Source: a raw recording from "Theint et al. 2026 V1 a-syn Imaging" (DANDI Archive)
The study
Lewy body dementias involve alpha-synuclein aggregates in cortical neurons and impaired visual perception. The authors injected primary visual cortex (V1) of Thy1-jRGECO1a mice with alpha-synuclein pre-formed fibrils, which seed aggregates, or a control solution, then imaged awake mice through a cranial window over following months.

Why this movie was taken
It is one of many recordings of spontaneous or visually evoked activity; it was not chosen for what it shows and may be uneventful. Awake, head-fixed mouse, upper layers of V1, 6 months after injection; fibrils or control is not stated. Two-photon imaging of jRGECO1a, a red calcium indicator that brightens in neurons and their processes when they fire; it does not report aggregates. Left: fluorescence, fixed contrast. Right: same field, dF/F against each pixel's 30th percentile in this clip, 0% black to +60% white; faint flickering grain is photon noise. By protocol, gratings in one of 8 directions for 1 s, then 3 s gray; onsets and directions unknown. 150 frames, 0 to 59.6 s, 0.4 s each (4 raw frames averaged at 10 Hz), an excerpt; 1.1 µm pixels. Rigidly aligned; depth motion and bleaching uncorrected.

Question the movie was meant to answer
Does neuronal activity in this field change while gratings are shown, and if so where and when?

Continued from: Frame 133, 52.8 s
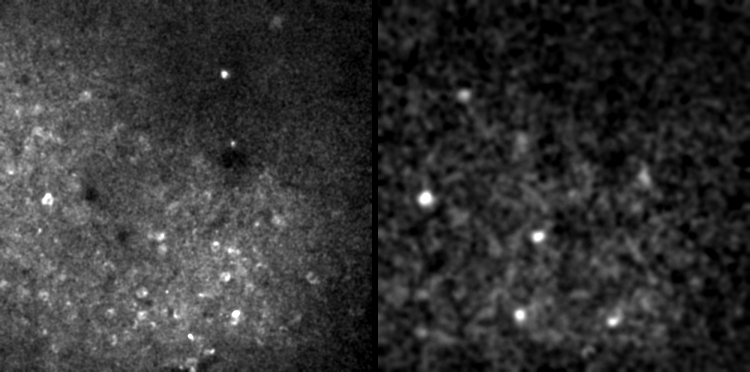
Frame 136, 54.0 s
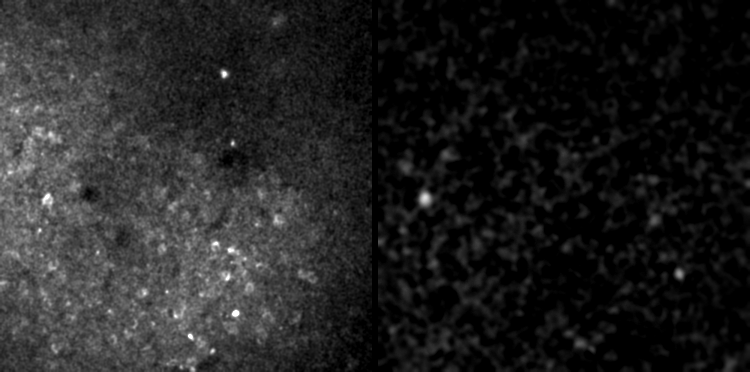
The five-cell group ends almost at once, while one left-side pyramidal neuron stays active, probably from prolonged or repeated spiking. That soma dims at 53.2 s, brightens again at 53.6 s and still stands out in raw fluorescence and dF/F at 54.0 s. It has fired for several frames before, from 27.6 to 28.8 s, also outside the grating-linked slots.

At 53.2 s the neuron at the bottom left of the cluster leaves a remnant, while the other three are essentially lost within one frame. For a sensor that halves in well under 0.4 s, this simply means their spiking stopped.

At 53.6 s a soma up and right of the persistent one rises, with weaker cells in the upper-left corner, lower left and near the cluster's upper edge. By 54.0 s most have faded as the pooled signal returns to baseline with rings unchanged, and the cell beside the right-side ring rises on schedule. That neuron has been the earliest to respond in many cycles, so a new grating response is probably beginning.

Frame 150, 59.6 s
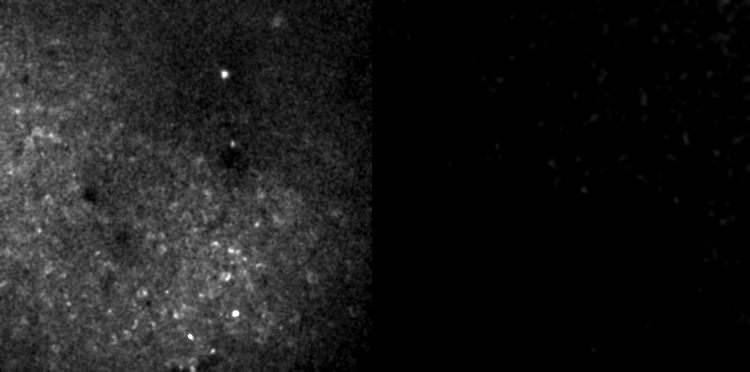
The grating-linked cycle continues to the end. At 54.4 to 54.8 s two left-side somata and one left of the cluster brighten in raw fluorescence and dF/F, with a weaker patch right of the central vessel gap. These three somata were active at 22.4 to 22.8 s, eight cycles earlier. The pooled signal then sinks about 9% below baseline at 55.2 s and is back by 56.0 s, when no cell stands out. Between slots, a lower-left soma is active from 56.8 to 57.6 s, when a soma left of the cluster also brightens.

At 58.8 s two adjacent sites brighten right of the central vessel gap, one of them the upper cell of the 2.4 and 34.4 s pair, with a weak rise beside the cluster's upper edge. The corresponding slot eight cycles earlier, at 26.4 s, was also weak and included that edge cell.

The lull at 59.6 s, again about 9%, leaves rings sharp and the solid bright spots nearly constant, so it probably reports less activity and not lost focus. Overall, sparse firing locked to the grating cycle is well supported, although exact onsets remain unknown.

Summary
Pyramidal neurons in upper V1 report spiking through jRGECO1a, which in Thy1 lines halves within about 0.11 to 0.18 s (PMC6181368), so a burst can vanish one or two frames after it ends. Firing is sparse, with most cells near baseline at any moment. Two patterns alternate. Every 4 s, for about a second, a small set of separated somata fires, most strongly at 2.4 to 2.8, 18.4 to 18.8 and 34.4 to 34.8 s. Between these slots other cells fire, many in the lower cluster and left, as at 31.2, 44.4 and 52.8 s.

The neuropil follows the same cycle. It is high before each slot and falls below baseline around or just after it, for example at 7.2, 11.6, 35.6, 47.6, 51.6 and 59.6 s. Rings keep their shape in these lulls and the solid bright spots change only a few percent while the field swings by 20% or more. The swings are therefore probably activity, not illumination or large depth shifts, though small depth shifts cannot be excluded.

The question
Yes, very probably. The field's strongest rhythm is exactly 4.0 s, about 21% of its variance, and it is absent in a black-screen recording of this mouse. Of 164 active sites, 41 are reliably more active from 2.0 to 3.2 s of each 4 s, counted from the clip's start, where about 2 would be expected by chance; 28 are less active then. They lie mostly in the middle of the field, left and right of the central vessel gap and cluster. The neuron beside the right-side ring rises first, near 2.0 s, in most cycles.

Membership changes from slot to slot and returns after eight cycles, 32 s. All seven slots seen twice repeat their pattern (correlations 0.23 to 0.54; shuffled order never matched this), and this repeat is confined to the same part of the cycle. Direction-tuned responses to eight gratings in a fixed order explain that best. Onsets are not in the file, so the grating is placed in this window by inference, and a response just after it ends is not excluded.

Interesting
1. Two adjacent neurons right of the cluster fire together at 2.4 and again at 34.4 s, and the upper one also at 14.4 and 46.4 s. They probably share a preferred direction, with the upper cell more broadly tuned. I am fairly confident that the cells are the same. Stimulus logs and all repeats in the full recording would give their tuning.

2. Pooled signal falls while selected cells fire. Inhibition recruited by the grating could do this, as could a change in arousal or eye position locked to the stimulus. The fall is clear; its cause is a guess. Pupil and running records, and imaging of labelled interneurons, could separate these.

3. A few solidly bright spots stay nearly constant throughout. Sensor trapped in lysosomes is a good candidate, since jRGECO1a accumulates there and responds less (PMC4846379), but lipofuscin or filled cells remain possible. Emission spectra and matched histology, including LAMP-1 and phosphorylated alpha-synuclein, could tell them apart. The channel itself says nothing about aggregates.

